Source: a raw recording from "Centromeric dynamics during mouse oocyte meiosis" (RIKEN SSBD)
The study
A set of confocal time-lapses of mouse oocytes in meiosis, concerning SUMO, PIAS ligases, Sgo2 and PP2A at centromeres, and centromeric cohesion.

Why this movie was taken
It is one of several recordings of oocytes expressing mNeonGreen-PIAS1-CENP-C, listed beside others expressing mNeonGreen-CENP-C. The likely purpose, not stated, is to place the SUMO ligase PIAS1 at centromeres through CENP-C, with CENP-C alone as the comparison. Left panel: fluorescence, a maximum projection of 10 planes 2.7 µm apart; green is the fusion, magenta is H2B-mCherry (chromosomes). Right panel: transmitted light, middle plane only. 0.068 µm per pixel; field 30 µm. 59 frames, about 15 min apart, 0 to 872.7 min. The meiotic stage at time 0 and any treatment are not recorded. Depth is lost in the projection, and objects outside the planes or field are not seen. Whole-field jumps are probably microscope re-centring. Images are smoothed, gamma 0.8, with one fixed contrast per channel, so a weak channel can show mostly background; bleaching is uncorrected.
Question the movie was meant to answer (inferred): how do the chromosomes and the green fusion signal behave over time in an oocyte expressing PIAS1 fused to CENP-C?

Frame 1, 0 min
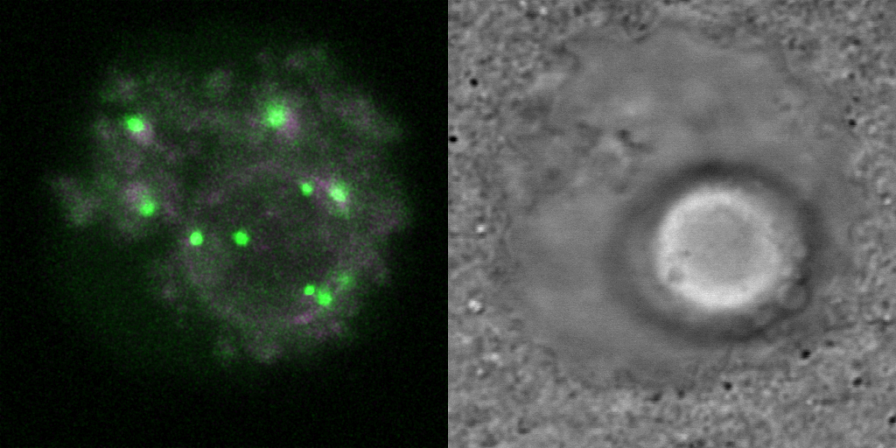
This is a fully grown or nearly grown mouse oocyte in meiotic prophase arrest. The nucleus, called the germinal vesicle, is intact: transmitted light shows smooth nucleoplasm bounded from granular cytoplasm, with one large, round nucleolus. H2B-mCherry chromatin is still decondensed, in faint patches through the nucleus and a weak rim around the nucleolus, with no separate bivalents.

When arrest ends, Cdk1 activation normally breaks down the nuclear envelope. The 20 bivalents then condense and are aligned by a spindle. At anaphase I separase cleaves arm cohesin, while Sgo2-PP2A protects centromeric cohesin so that sister chromatids stay together until meiosis II. CENP-C is an inner kinetochore protein, so fusing PIAS1 to it probably brings SUMO ligase activity to centromeres, testing whether local SUMOylation alters that protection or chromosome behaviour.

The fusion is already concentrated in about nine or ten bright foci. A weaker layer of it lies over the chromatin patches, above a faint nuclear haze, so it is not confined to centromeres. Several foci overlie or border the nucleolus; others lie beside H2B-rich patches farther out. Twenty bivalents carry 40 centromere pairs, so these few foci probably represent centromeres clustered at shared heterochromatin, although projection overlap and centromeres outside the planes also lower the count. Foci alone cannot show whether the ligase is active.

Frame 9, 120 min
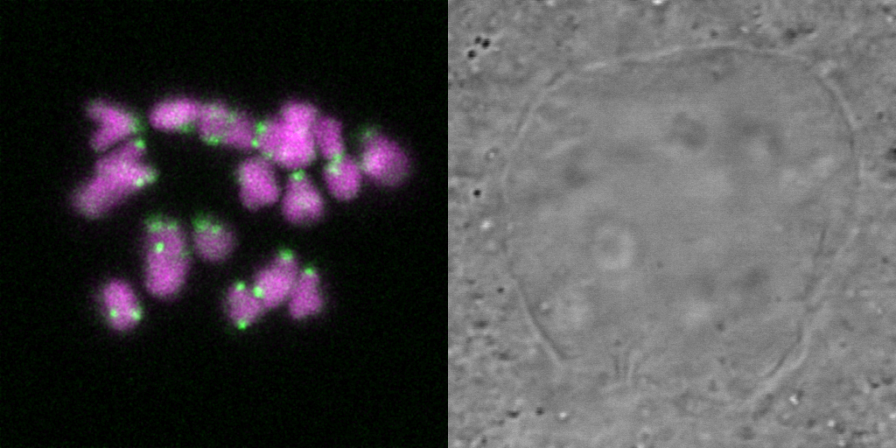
The oocyte has left prophase arrest and entered prometaphase I, probably through Cdk1 activation. Chromatin gathered against the nuclear periphery and nucleolus by 45 min, while the nucleolus was still intact. Between 45 and 60 min the nucleolus dispersed to a small remnant and the nuclear fusion haze vanished. Envelope breakdown in that window would explain this, letting soluble fusion dilute into the cytoplasm. Open loops of H2B chromatin, probably bivalent arms held by chiasmata, then shortened into compact, mostly separate bodies by 105 min.

The large foci resolved into many smaller ones, often paired, at the chromosome ends, where telocentric mouse chromosomes carry their centromeres. This supports the earlier reading of clustered centromeres. The fusion is not only centromeric: after the haze has gone, a weaker, even layer still coats the arms, more than ten times the surrounding background. Oocytes expressing CENP-C without PIAS1 show the same layer, so it probably reflects excess CENP-C binding chromatin and not the ligase.

The bivalents remain scattered, so congression is incomplete. Folded lines around a granule-poor region are probably envelope remnants or ER enclosing the future spindle area; the spindle is unlabelled.

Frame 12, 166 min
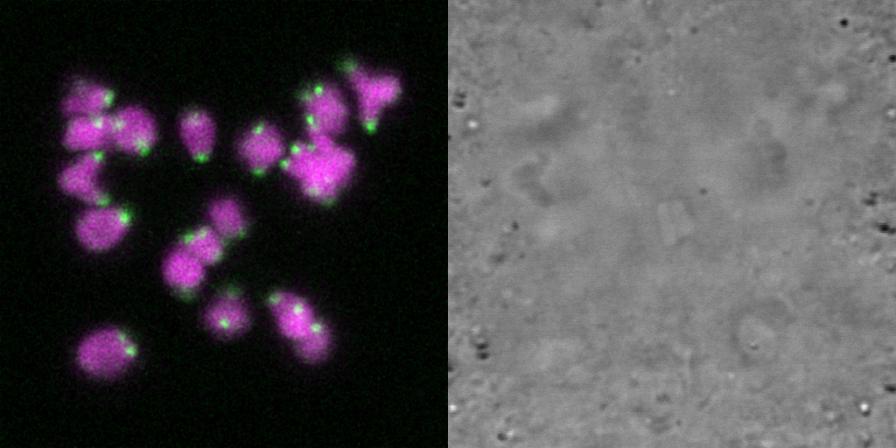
The oocyte is still in early prometaphase I: its bivalents are becoming rounder and better separated, but not gathering at an equator. They spread slightly and end up around a largely chromosome-free region, with several still touching. One tangled group loosens enough by 150 min to expose a V-shaped bivalent with fusion foci at two of its tips.

Many centromeres point inward. Bivalents on one flank carry their foci on the side facing the open region, as does the isolated outlying one. In mouse oocytes, bivalents move along the surface of an early, ball-shaped spindle toward its future rim, forming a prometaphase belt [PMC12457643], so an early spindle probably sits here, though unlabelled. A few round bivalents show foci on opposite sides, but projection prevents calling this stable bi-orientation.

The folded boundary breaks up by 135 min and is largely gone from the middle plane by 150 min, consistent with dispersing envelope remnants or ER. PIAS1-CENP-C foci stay bright at the centromeres, while its weaker layer along the arms is steady to 135 min and then begins to fade, although H2B does not.

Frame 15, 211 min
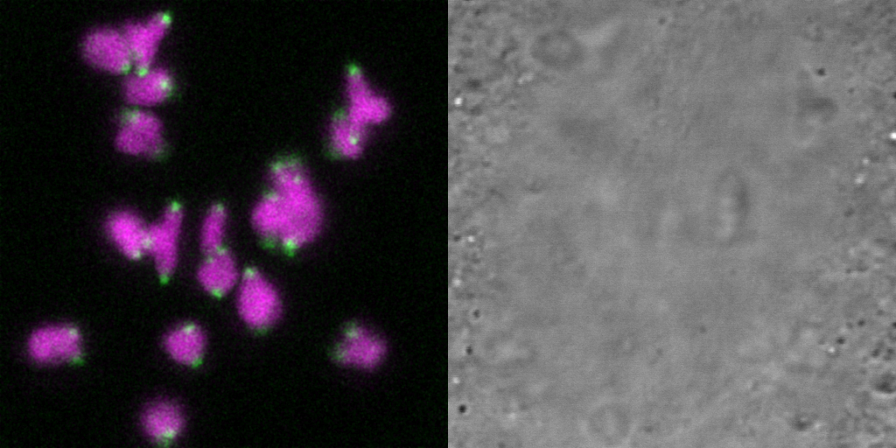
The spindle is probably becoming bipolar and elongating, because bivalents are now being stretched along a shared axis without gathering on a plate. By 181 min several central bivalents carry PIAS1-CENP-C at opposite ends. By 196 to 211 min two or three are drawn into spindle or rod shapes with foci at both tips, and these long axes run roughly parallel. That pattern suggests homologous kinetochores are pulled toward opposite poles while chiasmata, held by arm cohesion, resist. The V-shaped bivalent fits too: its tips point along the same axis, with its arms bulging outward.

Attachment is still uneven. One outlying bivalent keeps both foci on its inward side, and another near the end of the array has them facing outward, so these may be attached to one pole or only laterally. The set also spreads along the axis, some leaving or entering the field, so congression has not begun. The crowded group's foci lie mostly at its two ends by 211 min. No bivalent visibly separates. The fusion's arm layer has dropped to a little over half its 120 min level, while H2B and the centromeric foci hold up much better, so the fusion is probably leaving the arms or being lost from them first.

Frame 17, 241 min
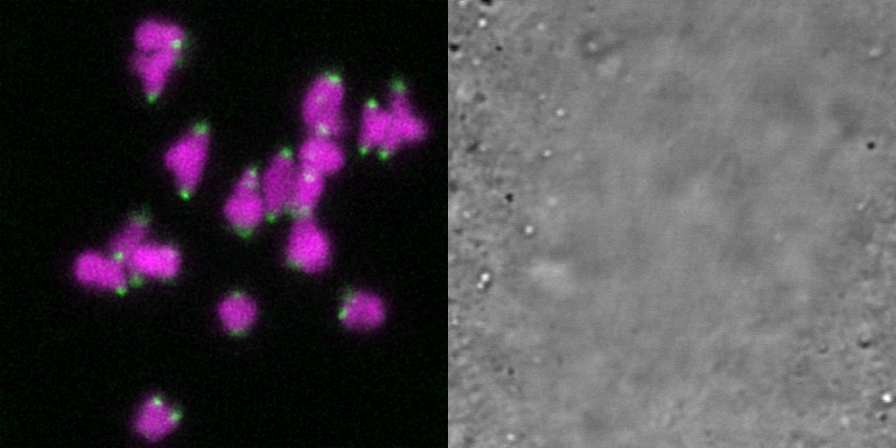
The spindle is now pulling more bivalents toward opposite poles, but it does not yet hold them on one plate. At 226 min four or five bivalents, two of them slim rods, lie side by side in an oblique row, most with PIAS1-CENP-C foci at both tips and their long axes nearly parallel. By 241 min that row has loosened: several stay stretched along the same axis but sit at different levels, and the crowded group has opened into a column along it. Alignment is therefore partial and unstable, probably because kinetochores are still exchanging or correcting microtubule attachments, though some of this could be spindle rotation within the projection.

Outlying bivalents remain. The one on the flank keeps both foci on its inward side, suggesting it is still not bi-oriented. The V-shaped bivalent, if tracked correctly, shows little change in tip separation, so chiasmata and arm cohesion are probably resisting a fairly steady pull. No homologues visibly separate. The fusion's foci stay at centromeres, and its weaker layer along the arms keeps fading.

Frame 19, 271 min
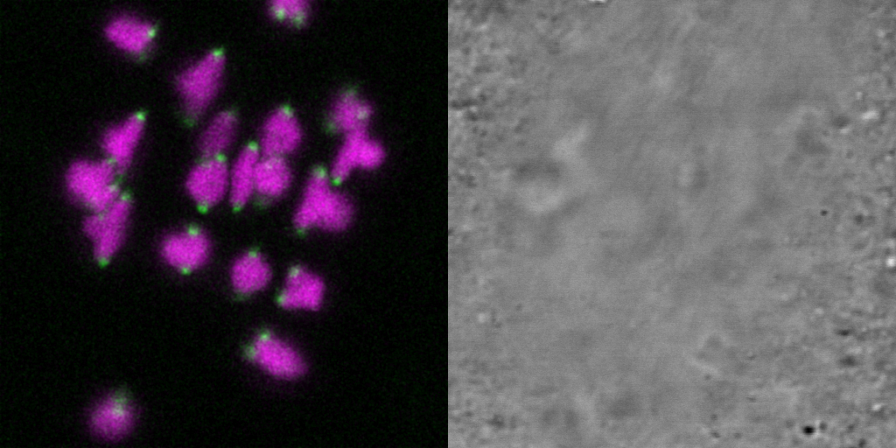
Bi-orientation is spreading through the bivalent set faster than congression. By 271 min roughly ten bivalents, several of them slim or tapered, carry PIAS1-CENP-C at opposite ends along nearly the same oblique axis, so a bipolar spindle is probably pulling most homologue pairs. The crowded column separates by 256 min, when four bivalents form a neat side-by-side row. By 271 min the central bivalents again overlap at different levels, so ordering is repeatedly gained and lost, probably as attachments are corrected, although spindle rotation could contribute.

Bivalents still span most of the field. The one on the flank keeps its foci inward, and two at one end of the array also turn theirs toward its middle. These two may lie beyond a spindle pole, with kinetochores not yet captured from both sides.

About 19 bivalents are now visible, more than before, most likely because some entered the field or separated in projection. No homologues visibly part. The foci stay bright at centromeres, while the arm layer is down to about a third of its 120 min level, so the fusion has become steadily more confined to centromeres.

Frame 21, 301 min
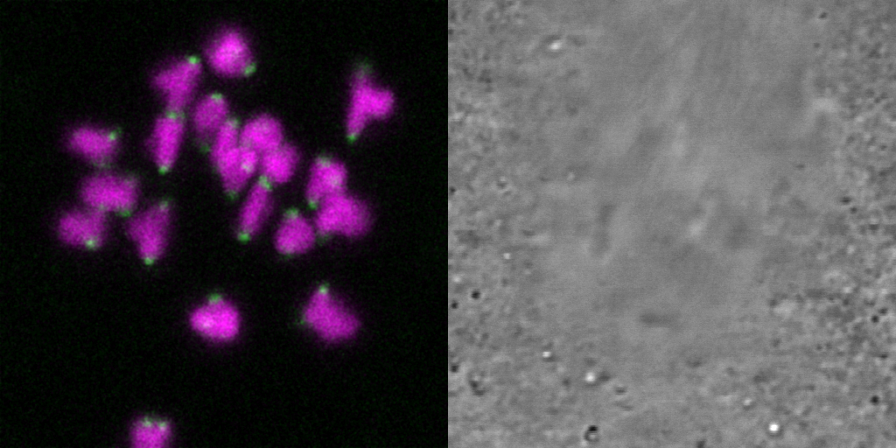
The spindle keeps pulling bivalents toward opposite poles but still cannot hold them at its equator. At 286 min four or five central bivalents draw into a tight side-by-side row, with PIAS1-CENP-C foci along both faces. By 301 min that row has broken into overlapping, staggered levels, although a slim rod and several tapered bivalents stay stretched along the old axis. This is a further cycle of alignment and loss, so microtubule attachment or force balance is probably still unstable.

Some bivalents may even be losing ground. A round one with foci on opposite sides at 271 min, if followed correctly, moves away from the central group and by 301 min shows foci clearly only on the side facing it, consistent with lost bi-orientation or a tilt in projection. The farthest outlier keeps both foci toward the array.

Faint streaks roughly parallel to the stretched bivalents now cross the granule-poor region, possibly spindle fibres. Homologues remain joined, and the fusion stays centromeric.

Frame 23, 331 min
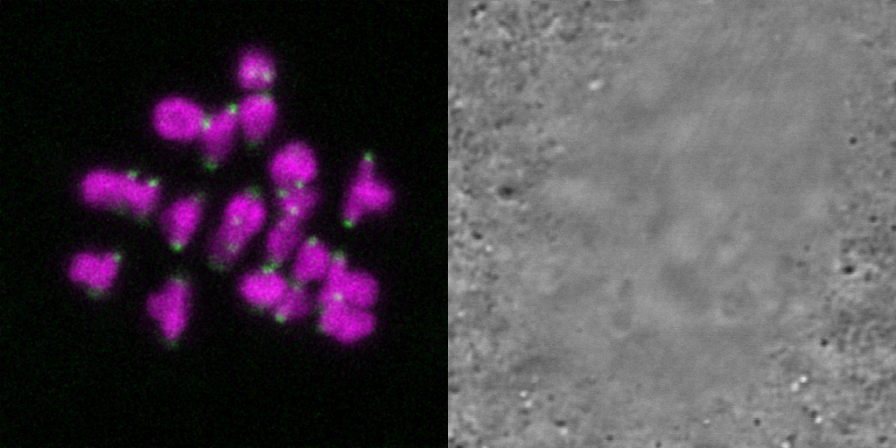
The spindle keeps many bivalents stretched but still cannot hold them at its equator, and only some strays come closer. A second bivalent touches the round one that had drifted off at 316 min; if this pair is followed correctly, it merges with the edge of the main group by 331 min, so the round one's retreat was probably temporary.

The farthest outlier is no longer in view. It was already cut by the field edge at 301 min, and without it the rest of the set spans about 21–23 µm both then and at 316 min. It has therefore more likely left the field than been recaptured, and the whole set has not clearly contracted.

At 316 min the central bivalents again form an oblique row, with PIAS1-CENP-C foci on both faces. By 331 min several lie end to end along the pulling axis, so alignment again fails, although tilt could contribute. Flank bivalents still turn most foci inward, suggesting incomplete bi-orientation. The V-shaped bivalent keeps its tips about 4–5 µm apart, consistent with intact chiasmata. No homologues visibly separate, and the fusion stays mainly centromeric.

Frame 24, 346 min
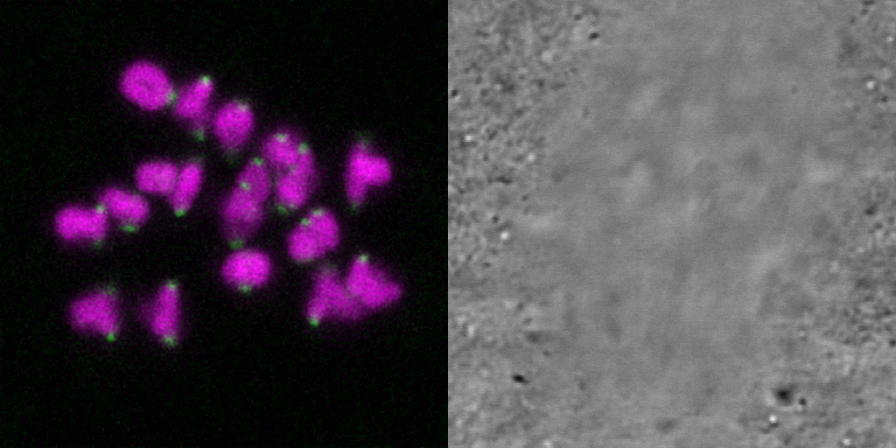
The spindle keeps the bivalents under bipolar tension but still distributes them over several levels instead of one plate, so prometaphase I continues. The end-to-end central column has loosened, and several slim or tapered bivalents there and toward one edge of the set now lie side by side, many with PIAS1-CENP-C foci at both ends of nearly the same steep axis. Others remain well off that row, and the visible set stays about 22–24 µm across, so it is neither gathering nor dispersing much.

Attachment seems to improve locally. A flank bivalent, if followed correctly, now carries its two foci at opposite ends along the axis, with its arms bulging outward, suggesting it has become bi-oriented. Its slim neighbour also stays stretched tip to tip. In contrast, the outermost round bivalent shows a clear focus only on its inward side, as does another at the flank, so correction is probably unfinished.

The V-shaped bivalent's tip separation is little changed, at about 4–5 µm. No homologues visibly part, and the fusion remains mainly centromeric.

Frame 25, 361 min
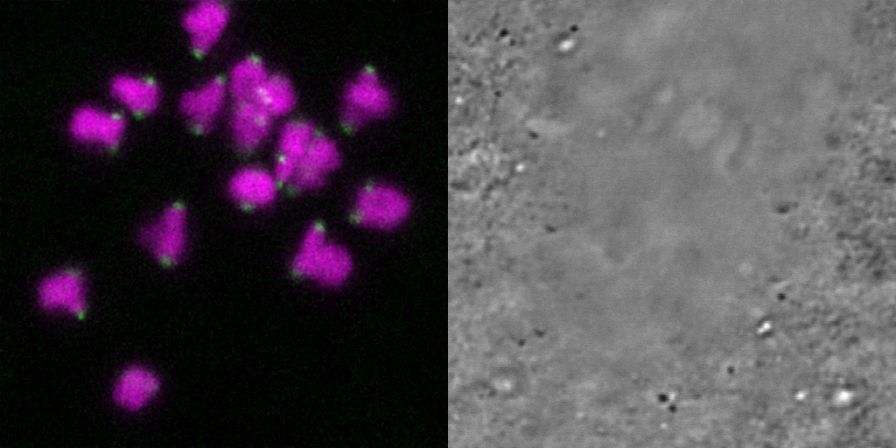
Prometaphase I continues: the spindle keeps many bivalents under bipolar pull but still forms no plate, about five hours after envelope breakdown. Two CENP-C oocytes filmed the same day had most bivalents stretched in one row by about 4 to 5 hours, so this oocyte looks slow, but a second PIAS1-CENP-C oocyte gathered its bivalents sooner, so the delay cannot be blamed on PIAS1. Most bivalents shift together, probably through re-centring, which brings a round outlier into view. It lies about 17 µm from the middle of the set, much where the far outlier was at 301 min, so that bivalent had probably stayed out of view and uncongressed.

The flank bivalent that seemed newly bi-oriented stays stretched with foci about 4 µm apart, as does a slim tapered one, so tension and cohesion hold. Two outlying bivalents on the opposite flank, and one behind that stretched flank, keep both foci inward, suggesting incomplete bi-orientation.

An overlapping pair at one flank resolves into two bodies, each with two PIAS1-CENP-C foci, more likely two bivalents than parted homologues. The V-shaped bivalent is a different body and remains single, with its tips still about 4.4 µm apart.

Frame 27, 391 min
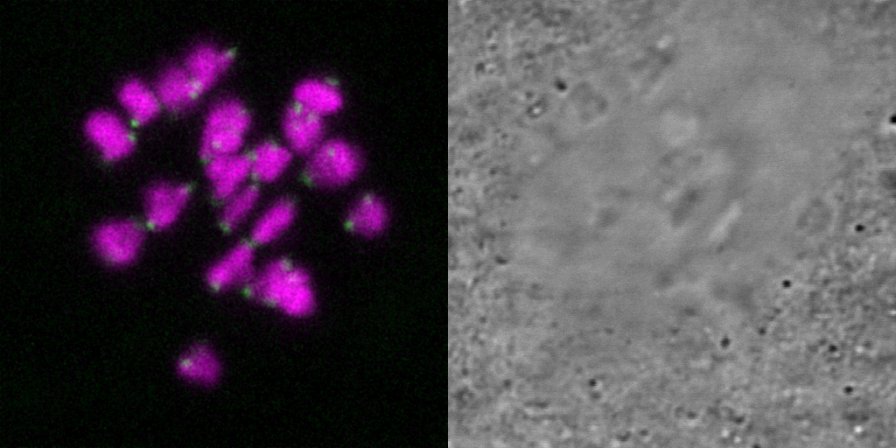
The spindle briefly comes closer to building a metaphase plate, then loses part of it. At 376 min five or six central bivalents stack side by side in a ladder, several with PIAS1-CENP-C foci on opposite faces, and two slim rods continue beyond it. By 391 min the ladder has broken into staggered levels, with two rods nearly end to end. Three rods and a tapered bivalent now lie along almost the same axis, so bipolar pull persists while equatorial positioning fails. Attachment correction or uneven forces could explain this, although spindle rotation may contribute.

The outlying bivalents have moved closer to the main set, but several still show foci mainly on their inward sides, so bi-orientation is probably incomplete.

About 20 bodies can be distinguished at 376 min, matching a full set of intact bivalents. The rods' foci stay about 3.5–4 µm apart, suggesting that chiasmata and arm cohesion still resist the pull. The fusion remains centromeric.

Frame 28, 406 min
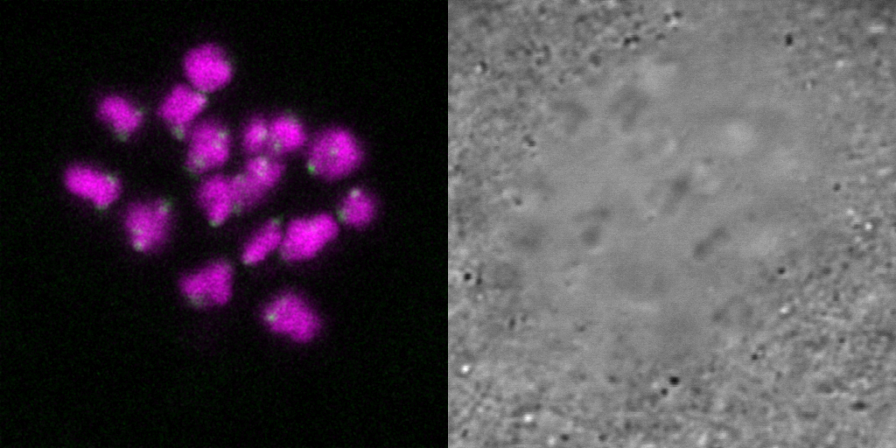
The oocyte remains in prometaphase I: its spindle still pulls several bivalents toward opposite poles, but the end-to-end rod arrangement has given way to another scattered, staggered one. One slim rod and a longer central bivalent still carry PIAS1-CENP-C at both ends, roughly along the previous axis, with foci about 3.3 µm apart. Their length has hardly changed, so chiasmata and arm cohesion probably still balance the pull.

The set is slightly more compact along its long dimension, but outlying bivalents on both flanks keep their foci inward. One broader bivalent inside the left flank has foci at opposite ends, suggesting bi-orientation despite lying far from the centre. Bi-orientation and congression thus remain uncoupled.

Only about 16 bodies are distinguishable, probably through overlap or loss from the imaged depth. A small round one could be a bivalent seen end-on; it is not evidence of homologue separation. The fusion remains centromeric.

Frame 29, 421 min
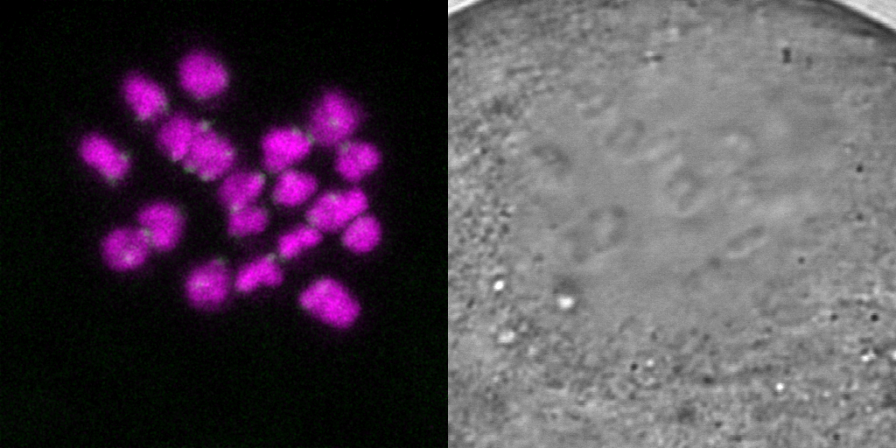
Prometaphase I continues, with the spindle still pulling on bivalents without gathering them on a plate. The crowded centre has opened, and about 19 or 20 bodies can again be distinguished, so the lower count at 406 min was mostly overlap or depth, not lost chromosomes.

Two slim bivalents and a broader one now form an end-to-end chain along the familiar oblique axis. One rod remains about 3.5 µm long, consistent with intact chiasmata. A side-by-side pair on the opposite side carries PIAS1-CENP-C on both faces, suggesting bi-orientation along that axis. Many others look rounder, some with a focus near the middle, so they may be seen end-on or under less pull. The two outermost flank bivalents still turn their foci inward.

The oocyte edge has entered the field, perhaps as the chromosome region moved toward the cortex, but re-centring or refocusing could also reveal it. No homologues visibly separate, and the fusion remains centromeric.

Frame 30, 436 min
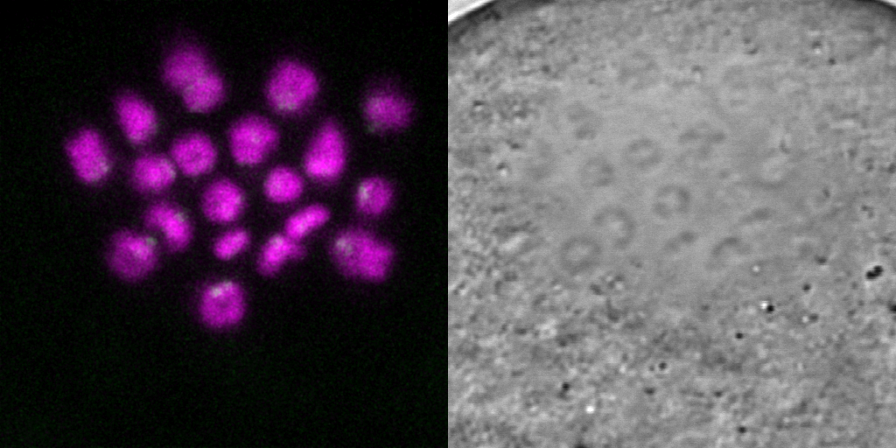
The oocyte's spindle has probably turned so that its axis points toward the viewer, showing the bivalents as a broad, loose plate seen face-on. The end-to-end chain and the side-by-side pair at 421 min are gone, and about 19 or 20 mostly round bodies now stand clear of one another over roughly 23 µm, up from about 21 µm. Central bivalents look round, PIAS1-CENP-C foci are faint or near their middles, and more bivalents share the transmitted-light plane, as ring-like outlines. A CENP-C oocyte filmed the same day took on the same appearance when its established plate turned face-on, but its disc was only about 17 µm across, so here the plate is probably wider and less tightly gathered.

Three slim bivalents still lie in-plane, so the turn is incomplete or these are tilted. Weaker bipolar pull, letting bivalents relax and spread, could add to the picture.

Many peripheral bivalents turn their foci inward. In a view along the spindle, some inward-facing kinetochores that earlier notes read as incompletely bi-oriented may instead have been tilted. Roundness and spacing do not indicate homologue separation, and the count still fits intact bivalents. The fusion remains mainly centromeric.

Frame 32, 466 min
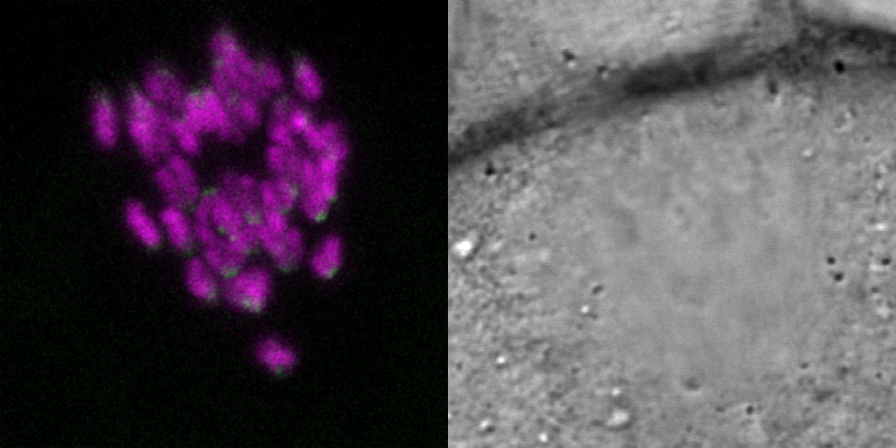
The oocyte has very probably entered anaphase I, with APC/C-activated separase cutting arm cohesin and releasing the chiasmata. At 451 min the round bivalents were still mostly separate, in the same face-on array. By 466 min they are replaced by a crowded set of slimmer, dimmer bodies, apparently more than 20, around a chromatin-poor gap.

PIAS1-CENP-C supports this. Bodies on the side nearer the cortex tend to carry foci at their cortical tips, and those on the opposite side at their inner tips. Centromeres thus lead toward two poles, unlike the inward-facing foci before. Spindle rotation alone would not explain the added bodies.

The outer bodies overlie a darkened band at the oocyte's edge, and material resembling cytoplasm lies beyond that band, so the cortex may already be bulging outward over the outer set to form the polar body.

The sets still overlap and some bodies lie apart, so segregation is incomplete. Whether these are homologues with paired sisters or prematurely separated chromatids, as weakened Sgo2-PP2A protection might allow, cannot be counted here.

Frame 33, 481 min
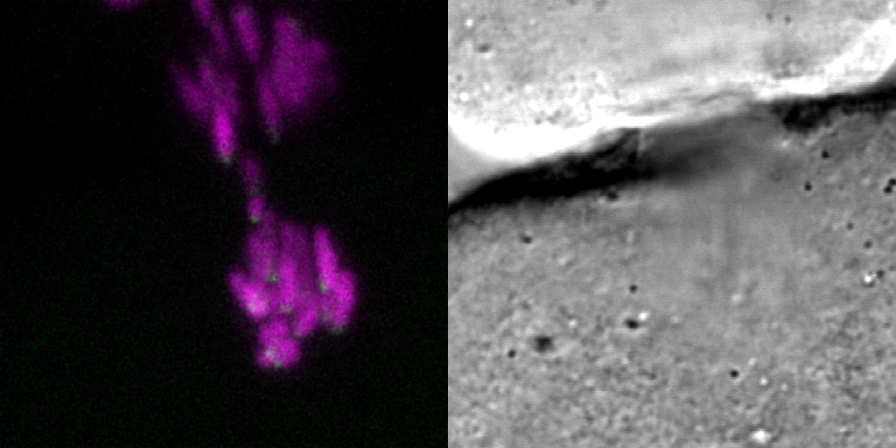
Anaphase I is clearly under way: in one 15-min interval the spindle has pulled the overlapping sets into two, about 14 µm apart along an axis running from the cortex inward. The inner set is a tight bundle of parallel rods. The outer set is looser, partly outside the field, and in projection lies beyond the oocyte's darkened edge. A granule-poor column with faint fibre-like streaks, probably the spindle midzone, runs up to that edge. This suggests chromosomes entering a forming polar body, but no completed cleavage is visible.

PIAS1-CENP-C stays at centromeres, leading toward the inner pole in much of the inner set. Two bodies at the near end of the outer set carry foci at their inner tips, as does a lagging one in the gap. The simplest reading is that these belong to the inner set and are being pulled inward late, though merotelic attachment could also hold them back. Two small bodies lag between the sets, possibly single chromatids or one stretched chromosome, so failed sister cohesion remains possible but unproven.

